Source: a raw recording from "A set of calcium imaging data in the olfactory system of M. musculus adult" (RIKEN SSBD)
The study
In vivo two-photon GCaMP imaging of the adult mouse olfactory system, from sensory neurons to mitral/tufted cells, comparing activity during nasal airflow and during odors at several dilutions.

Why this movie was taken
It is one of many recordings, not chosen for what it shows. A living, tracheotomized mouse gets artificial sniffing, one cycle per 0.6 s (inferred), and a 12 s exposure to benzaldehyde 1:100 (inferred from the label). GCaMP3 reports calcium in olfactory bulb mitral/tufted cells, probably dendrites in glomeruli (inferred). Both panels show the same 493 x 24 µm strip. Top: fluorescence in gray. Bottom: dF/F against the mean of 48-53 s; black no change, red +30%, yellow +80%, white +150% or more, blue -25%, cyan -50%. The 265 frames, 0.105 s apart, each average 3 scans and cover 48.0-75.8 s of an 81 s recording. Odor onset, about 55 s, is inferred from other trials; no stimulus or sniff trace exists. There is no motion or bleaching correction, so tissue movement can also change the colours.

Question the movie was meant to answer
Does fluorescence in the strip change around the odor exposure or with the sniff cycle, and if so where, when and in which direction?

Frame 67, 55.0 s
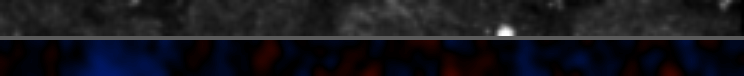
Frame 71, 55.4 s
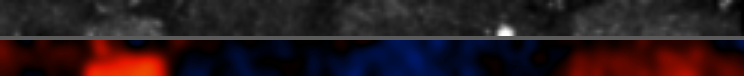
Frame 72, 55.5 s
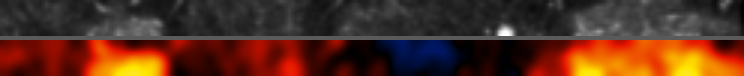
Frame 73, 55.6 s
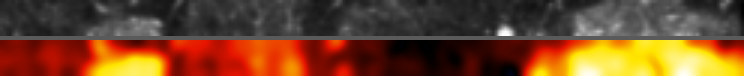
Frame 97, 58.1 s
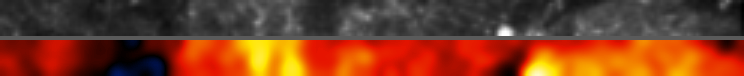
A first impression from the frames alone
The earliest-responding tuft is also the one that switches off, smoothly and without sniff pulses. Frames: the left tuft leads at 55.4 s, averages about +100% at 55.8-56.1 s, falls to about +30% by 57.3 s and baseline by 58.1 s, and never bursts again while neighbours burst on every sniff. Its fall is slower than the decay of one right-region burst (+65% to +29% within about 0.3 s), so it is not just one volley clearing. Inference: a large early input may trigger lasting presynaptic or periglomerular inhibition, receptor desensitization, or depolarization block of sensory neurons with the highest affinity. The missing ripple during a fall lasting several sniffs is the unexplained part.

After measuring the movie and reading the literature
One odor channel fires smoothly, then shuts off
In all four repeats of a strong almond-like odor in one mouse, one small patch of its olfactory bulb lit up first, glowed for about a second with almost no sniff rhythm, and went dark within about three and a half seconds, although the odor continued and neighbouring patches kept pulsing with each sniff.

Untested first: no lower dilution, sensory-axon movie or inhibitor experiment was available. The cause of the shut-off therefore cannot be told from these data, and everything below concerns one tuft in apparently one animal.

Glomeruli receiving an inhaled odor usually pulse once per sniff. In this strip of mitral/tufted dendrites most territories do so at 1.66 Hz through the 12 s of benzaldehyde. The left tuft does not. In 4 of 4 trials it reaches half its rise 0.04-0.10 s before the next region, holds a smooth plateau, falls to 10% by 57.7-58.5 s, and does not return while odor continues. That lead is one frame or less, and one stricter onset criterion gives a tie in one trial. Raw frames show a sharply bounded tuft dimming in place.

The missing rhythm survives its controls. On the plateau the sniff-frequency component is about 1% of the signal against 11-15% in the right region, and an injected 5% ripple is recovered. During the fall it is no larger than other frequencies in 4 of 4 trials once the slope is modelled properly. It is not cancelled by spatial averaging (16 tiles per trial) or by averaging three scans per frame.

Some measurements go the other way. A bright process has only 5-6% ripple yet stays active, so weak rhythm alone does not predict shut-off. A trace of ripple persists in the tuft during the later odor, possibly scattered light. The fall is not slow throughout: it ends near the fastest burst decay, so the last part may be indicator clearance. Much of the deep blue afterwards is dimming of the whole left side in this trial; the other three show only 11-23% suppression.

For mechanism, rhythm is missing before amplitude is lost. A strongly driven sensory population that does not recover between inhalations, and then adapts or stops spiking, would explain both stages and is my preferred guess. Inhibition in the bulb is a serious rival, since output can adapt while input stays fairly stable (PMC8474650), and indicator saturation may flatten the plateau.

The phenomenon is of a known kind. Glutamate imaging reports sniff-driven responses that become highly adapting at higher concentration, with matching calcium signals (PMC8059884). What I did not find in the passages read is the sequence of early rise, sniff-free plateau and complete shut-off. The probable source paper and Lecoq 2009 could not be read, so either may already show it.

Verdict: a real, repeatable response in one glomerulus, of modest novelty, with its cause open.

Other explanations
1. Bulbar inhibition (periglomerular, presynaptic GABA-B/D2, lateral). For: delayed about 1 s; suppression below baseline in 13-15; bulb output can adapt while input stays stable (PMC8474650); inhibition used to explain non-monotonic sensitive glomeruli (PMC11908152). Against: ripple is missing before the fall, which simple inhibition does not explain; suppression usually mirrors glutamate input (PMC8059884). About 0.28.
2. Depolarization block of the mitral/tufted dendrites. Against: would be expected to hold calcium high, yet fluorescence reaches baseline or below. About 0.07.
3. Indicator saturation or slow calcium hides ripple. For: the brightest process (+3 to +4) also has weak ripple, 0.051-0.062. Against: the right region at +3 keeps 0.11-0.15, and the tuft stays smooth at mid-range during the fall in 4/4. May flatten the plateau; cannot cause the shut-off. About 0.05 as full account of the smoothness.
4. Motion, focus, bleaching. Against: same timing in 4/4, lateral shift at most about 1 µm and mostly later, neighbours not transient. About 0.02 for the transient; likely part of the late blue in trial 11. Axial motion was not measured directly.
5. Early overshoot in odor delivery. Right region also declines from about +3 to +1. About 0.1 as contributor; cannot explain shut-off while neighbours pulse.

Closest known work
Nearest opened: PMC8059884 (passages). Same: in many glomerulus-odor pairs, sniff-driven glutamate transients onto mitral/tufted dendrites become highly adapting at higher concentration; calcium in these cells follows glutamate. Differs: glutamate as main signal, 4 s odor; an early sniff-free plateau followed by complete shut-off was not found in the passages read. That combination, in one glomerulus, is what is left as new.
PMC6666444 Lecoq 2009 'Peripheral adaptation codes for high odor concentration in glomeruli' (tried, not readable; known through PMC4585128 and PMC8059884): fast peripheral adaptation at high concentration in anesthetized rats. Possibly closer; ripple loss could not be checked.
PMC4585128 (opened at passages): M/T habituation after 30 s of odor is peripheral; slower.
PMC8474650 (opened at passages): bulb output adapts across repeats with relatively stable input; supports the inhibitory rival.
PMC11908152 (opened at passages): sensitive mitral/tufted glomeruli are non-monotonic with concentration; amplitude, not shut-off within a trial.
PMC7198493 (opened at passages): OMP-knockout sensory neurons burst then fall silent through depolarization (about 1.7 s up, 4.7 s suppressed after a puff); mutant neurons, Het did not silence.
PMC5890244 (opened at passages): strongest ligand gives an early excitatory transient in sister mitral/tufted cells; first-sniff scale, awake.

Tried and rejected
Drift as cause of the transient (rejected: 4/4 trials, shift small and later). Display clipping (rejected). Duplicate frames (none). Averaging of 3 scans per frame (rejected: would reduce a 1.66 Hz ripple only to 0.95 of its size, and the same averaging leaves neighbours' ripple visible). Averaging over the region cancelling out-of-phase parts (rejected by 16 tiles per trial). Missed ripple because of the falling slope (rejected by logistic detrending and injection, 4/4; the earlier polynomial test was weak in trials 11 and 13). 'Fall slower than clearance throughout' (rejected). Late deep suppression in trial 11 as purely biological (rejected). Loss of a pre-odor airflow ripple (not established). Excerpting: only 48-75.8 s of 81 s is shown, so final recovery was not seen; the narrow strip shows only part of the tuft, and its other parts or depths may behave differently.

